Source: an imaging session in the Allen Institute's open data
# Inhibitory cells in the visual cortex of a mouse that answers with its feet

By the rules of its task, this mouse did badly. It had to lick when a picture changed, and it earned water on only 28% of the changes. Its running wheel tells another story. It ran hard for most of the hour and braked at 73% of the changes it met on the run. Its tongue then often arrived a fraction of a second too late.

With stopping taken as the animal's answer, the inhibitory neurons of its primary visual cortex show a clear division. As a population they signalled a change about equally whether the mouse stopped or ran on. The larger difference was there beforehand, above all in cells near the cortical surface that are most active when the screen is blank. When those cells were quiet, the mouse stopped for one hard change in five. When they were active, it stopped for four in five. They may simply mirror how engaged it was.

## The circuit and the experiment

Cortical inhibition comes from several families of neurons. As known from other work, parvalbumin (PV) cells restrain the cell bodies of excitatory neurons, and somatostatin (SST) cells restrain their dendrites. VIP cells mostly inhibit SST cells and so can release excitatory neurons. Layer 1, at the surface, has further inhibitory types that sit among the inputs from higher areas. These families differ in visual tuning and in how they follow arousal (Bugeon et al., 2022, Nature).

In this four-month-old male, inhibitory neurons of all families made the calcium indicator jGCaMP8s. A two-photon microscope followed 542 of them at eight depths from 40 to 296 µm, about eleven times a second. Activity is given as ΔF/F, the percentage by which a cell's fluorescence exceeds its baseline. The recording does not reveal a cell's family, so every family name attached to these cells below is a guess.

The task used the eight natural images of the training set. One image flashed for 0.25 s every 0.75 s, with grey in between, until another replaced it. A lick 0.15–0.75 s after the change earned water. A premature lick postponed the change, and two trials in three ended that way. About 4% of flashes were left out. Five minutes of grey screen came before and after the hour of task, and a film closed the session.

## 1. Most misses were late answers

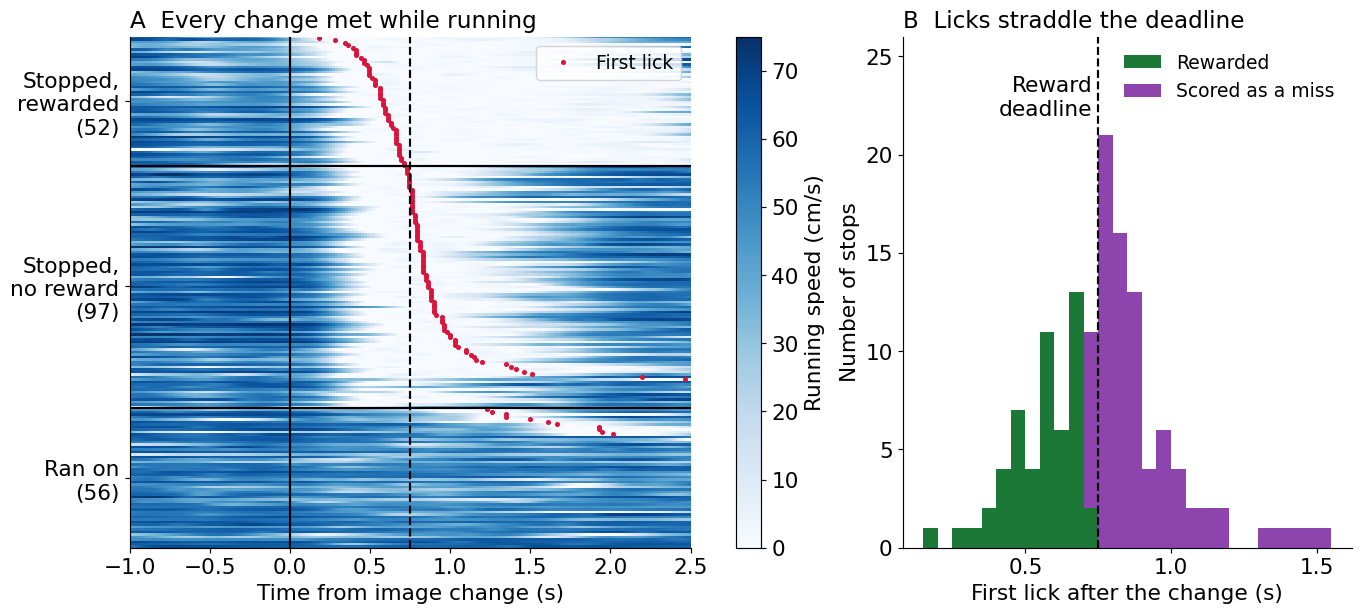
*Running speed and first licks around image changes. The dashed line is the nominal reward deadline; a few licks just inside it were scored as late.*

The mouse was moving for 84% of the task, and its median speed was 49 cm/s. It was running when 205 of the 221 scored changes arrived. It stopped at 149 of them, meaning that it lost more than half its speed within the response period; most often it came to a standstill. It did the same at only 12% of ordinary repeats.

Only 52 of those stops earned water. In 83 of the other 97, the mouse licked within 1.5 s, which accounts for just over half of all its 160 misses. First licks formed one broad hump with a median of 0.76 s, almost exactly on the deadline. The cause looks mechanical. The mouse stopped first and licked about 0.38 s later, and a faster run meant a later lick. It had been running at 45 cm/s before rewarded stops and 56 cm/s before unrewarded ones.

Some changes really were harder. Four images stopped the mouse 85–100% of the time when they appeared, and the other four only 35–64%. These are the easy and hard changes referred to below.

## 2. Cells near the surface fill the gaps between images

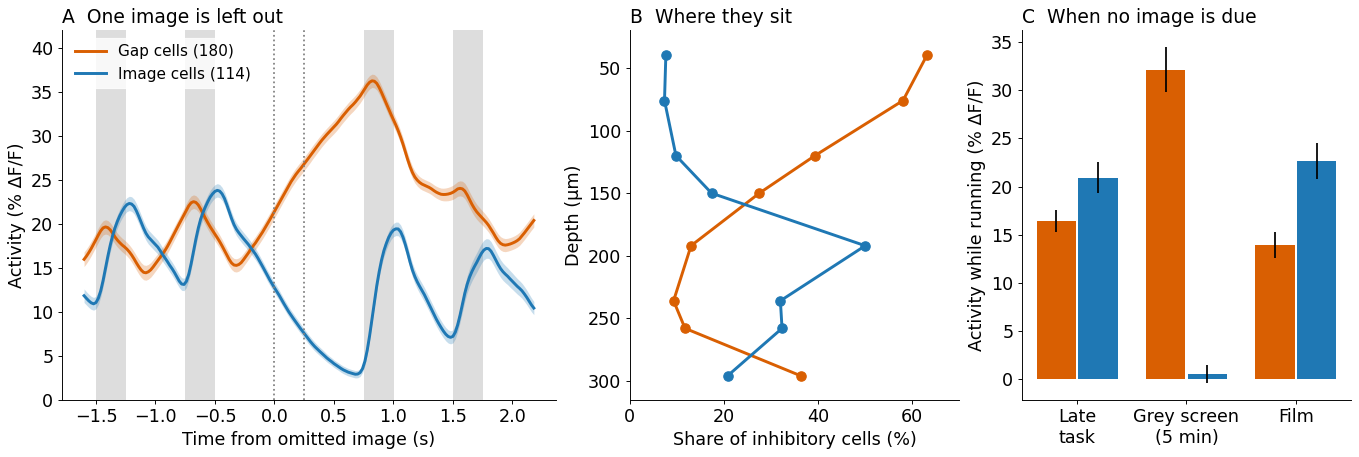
*Two groups of inhibitory cells during an omitted flash, across depth, and after the task. Grey bands are images; dotted lines mark the missing one.*

An omitted flash pulled the population apart. In 180 cells (33%), here called gap cells, activity climbed through the long blank. In 114 (21%), here called image cells, it drained away. The remaining 248 changed little or unreliably. These groups are the two ends of a continuum, but each cell held its place: responses to alternate omissions correlated at 0.97 across cells. The split was equally clear when the mouse ran steadily, and it was far larger in the cell bodies than in the surrounding tissue.

Depth sorted the groups. Gap cells were 60% of the inhibitory cells at 40–76 µm, nominally layer 1, and only 11% at 192–258 µm. Image cells went the other way, from 8% to 37%. The gradient reversed in the deepest plane, where gap cells returned to 36%.

VIP cells are known to ramp up between familiar images and through omissions (Garrett et al., 2020, eLife). Many gap cells are probably VIP cells. But they were 63% of the cells at 40 µm, where VIP cells should be a minority. If that depth is accurate, other layer 1 types probably share the behaviour.

The climb looks like surprise or expectation, yet two observations favour simple release from suppression. First, there was no sign of surprise when the image failed to appear. Gap cells rose at 22 percentage points per second just before that moment and 23 just after. Spiking recordings show the same unbroken ramp (Nitzan and Buzsáki, 2025, Science Advances). Second, when the task ended, gap cells rose and stayed high through five minutes of grey with no image due. During running they averaged 32% ΔF/F, against 16% late in the task and 14% in the film. Image cells fell from 21% to below 1% on the same grey screen.

The start of the task showed the reverse step, though a smaller one for gap cells. They fell from 25% in the last minute of grey to 17% in the first minute of pictures and then settled near 20%, while image cells rose from 7% to 25%. Pictures therefore seem to hold gap cells down, much as high contrast suppresses VIP cells (Millman et al., 2020, eLife).

## 3. Each flash brings a brief burst, a longer build-up and a dip

A repeated image drew three kinds of answer. Among the cells of neither group, 130 gave a clear response, on average a brief one, reaching half its height about 50 ms after onset. Image cells kept building, reached half height at about 90 ms and peaked near 280 ms, just after the picture had gone. Gap cells began to be pushed down at about 80 ms, reached their low point at 420 ms, and then climbed until the next flash. These times come from averages over many flashes and are uncertain by tens of milliseconds.

Brief responders and image cells differed more in how long they rose than in when they began. By 50 ms both had gained a little over 2 points, and their steepest rises were only about 15 ms apart. Image cells are also defined by fading in a long blank, which favours sustained responders. The brief response had the same shape as the glow of the surrounding tissue, which may supply part of it.

Image cells were the most selective. Image identity explained 28% of the flash-to-flash variation in a typical image cell, 15% in a cell of neither group, and 12% in a gap cell. Together, inhibitory cells identified the picture very well. On held-out flashes, 20 random cells named the right image out of eight 68% of the time, 80 cells 96%, and 160 cells 99%. Twenty image cells reached 83%, and twenty gap cells 56%.

A plausible guess is that PV cells answer briefly and broadly, while SST cells build up with local excitation and suppress the gap cells. Slower calcium signals in one family could also produce part of the difference. For a given image and running speed, gap cells and image cells fluctuated together from flash to flash (correlation 0.39). That link vanished once the surrounding glow was allowed for, so it could be either a shared drive or shared background light.

## 4. The cells signal a change even when the mouse runs on

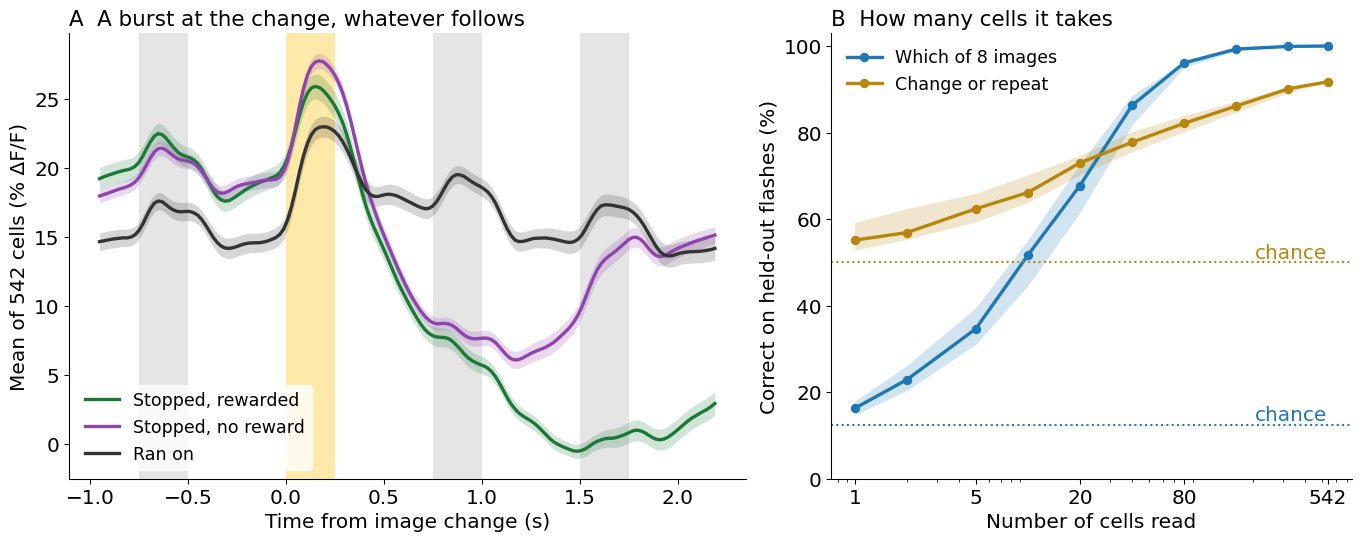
*Left: mean activity around a change (yellow), by what the mouse did. Right: how well randomly chosen cells identify the image or the change.*

A new image raised mean activity by 7.4 percentage points, against 2.2 for the repeat just before it. The response grew reliably in 304 cells (56%), including about half the gap cells, and shrank in one. The surrounding tissue brightened too, but 143 cells still gained with all of its glow subtracted. The extra drive was broad: cells gained at least as much for their least preferred image as for their favourite. That fits inhibitory cells pooling input from many excitatory neurons, a fresh set of which is recruited by each new picture.

Twenty cells told a change from a repeat 73% of the time, 80 cells 82%, and all cells 92%. The signal came before most of the braking. A single imaging frame taken 30–120 ms after onset already gave 80%, whereas the wheel's speed up to 100 ms gave 57%.

The burst said little about what the mouse would do. It measured 7.3 points when the mouse stopped and 7.7 when it ran on. The population pattern marked 88% of the run-through changes as changes, compared with 90% of those that stopped the mouse. Hard images drove bursts as large as easy ones. For a given image the pattern was slightly more distinct before a stop (correlation 0.20), which could reflect either better evidence or the first moments of braking.

So when the mouse ran through a change, its visual cortex had nearly always registered it, and the mouse itself typically slowed by 13%. The failure probably lay in how that signal was used, although the excitatory cells that carry it onward were not recorded.

## 5. Upper gap cells foretell whether a change will stop the mouse

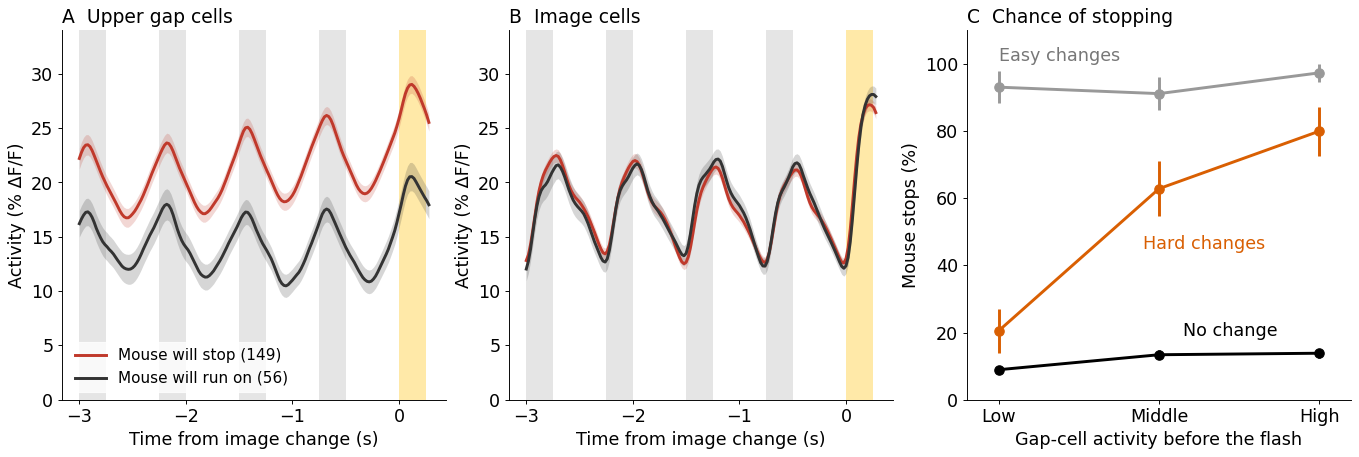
*Activity before the change (yellow), split by the mouse's later answer. Right: stopping at low, middle and high gap-cell activity.*

The 131 gap cells at 150 µm or shallower averaged 20% ΔF/F in the last blank before changes that stopped the mouse. Before changes it ran through, they averaged 12%. Image cells showed no such difference (17% and 18%), and running speed was nearly the same (51 and 53 cm/s).

Given one trial of each kind, the upper gap cells were more active before the stop 75% of the time, where chance is 50%. No time-shifted version of the trial sequence did as well. The score was 71–75% in each of the four upper planes and 72% and 75% in the two halves of the session. Ten cells were enough to reach 72%, and activity two flashes earlier still gave 69%. Deeper gap cells managed only 59%. But cells of neither group reached 68% and the surrounding tissue 66%, so the upper gap cells are the clearest reporters of a widespread state.

The effect lay in the hard changes. From the lowest to the highest third of gap-cell activity, stops at hard changes rose from 21% to 63% to 80%, with 30 to 39 trials at each level. Easy changes stopped the mouse more than 90% of the time at every level, leaving little room for an effect. False stops at repeats rose only from 9% to 14%, so the active state was more than a general urge to brake.

The cells appear to track engagement. After a rewarded change they stood at 21% before the next one, against 17% otherwise, and that next change was rewarded 56% of the time, against 16%. They had been just as high before the rewarded change itself, so a slow state that produces runs of rewards is likelier than a lift from the water.

Several results limit the claim. The correlation with stopping, 0.39, was untouched by allowing for which images were shown. It fell to 0.20 (p = 0.006) after also allowing for speed, time in the session, and recent licks and rewards. It survived further allowance for surrounding fluorescence and shifts of focus. On held-out trials, however, the cells added nothing to a prediction that already used the images and all that behavioural history. They also failed to predict stops at the flash after an omission. Pupil size was not available, so ordinary arousal remains a likely source.

Stimulating VIP cells in visual cortex can improve contrast detection (Cone et al., 2019, eNeuro). Active gap cells might likewise ease inhibition on excitatory cells and let a marginal change through. Yet the image cells, their presumed targets, were no quieter before stops. Gap cells may simply report a brain-wide state that acts elsewhere.

## 6. One repeat removes the change response, and one omission half restores it

Changes that the mouse ran through show adaptation without the disturbance of a stop. The population response went from 2.2 points for the last old image to 7.6 for the new one, and back to 1.8 at its first repeat. Adaptation was complete after a single flash.

Recovery was quick too. The cells of neither group give the cleanest measure, because their baseline stays level in the blank. During steady running they gave 1.6 points to a repeat, 7.4 to a change, and 4.9 to the same old image after an omission. Lengthening the blank from 0.5 to 1.25 s thus restored more than half of the change response. A likely mechanism is that synapses driven by the current picture weaken and then recover over a second or so.

The mouse behaved as though it shared this short memory. It stopped at 44% of the unchanged images that followed an omission, between its 12% for repeats and 73% for changes. The omission itself drew only 21%. But a larger inhibitory burst did not make such a stop more likely. What mattered was the picture: after an omission the four easy images stopped the mouse 71% of the time and the four hard ones only 15%. Recovery from adaptation may make an old picture look fresh, while circuits elsewhere decide which fresh pictures are worth braking for.

## 7. Inhibitory activity falls when the mouse stops to lick, and water does not restore it

When the mouse stopped at an unchanged image, 371 cells (68%) lost activity and only 10 gained. Across 142 stops well away from changes and omissions, the population fell from 19% to 7% ΔF/F. Gap cells and image cells both fell. Five random cells were enough to tell a stop from continued running 79% of the time.

Nearly nine in ten such stops came with licking, and those without it showed about half the fall. Eleven stops on the grey screen, where the mouse seldom licked, also produced a smaller fall, from 14% to 9%. The direction agrees with reports that running raises activity in VIP, SST and PV cells alike during visual stimulation (Pakan et al., 2016, eLife), probably through shared arousal and movement inputs.

Part of this signal is an artefact. The focus drifted by about 5–10 µm over the hour. Cells that faded with that drift dimmed most at stops (correlation 0.63), and cells that grew brighter with it flared briefly at the moment of braking. The brain evidently shifts when the mouse brakes. A real fall remains, however. Among 113 cells whose brightness was stable over the hour, 88% declined, and the group fell about two-thirds as far as the whole population. Even the cells that first brightened then sank below their starting level. The population reached its low point a third of a second after the wheel did, as decaying calcium would.

Water brought no broad rebound. While the mouse drank, 462 cells were below their earlier level and seven were above it, and those seven also rose at unrewarded stops. Reward activates most VIP cells across the cortex during early learning of an auditory task (Szadai et al., 2022, eLife). Here, any such response was absent or hidden by the halt that came with every drink.

## What this session suggests

In this one mouse, local inhibition carried two largely separate messages. A fast one said which picture was present and whether it differed from the last, and it arrived whether or not the animal acted. A slow one, strongest in the gap cells of the top 150 µm, varied with how ready the animal was to act on a hard change. Scoring by reward would have blurred this distinction, because most unrewarded changes had in fact stopped the mouse. Whether the upper gap cells help create that readiness or only reflect it would take an experiment that silences them in the blank before a change.

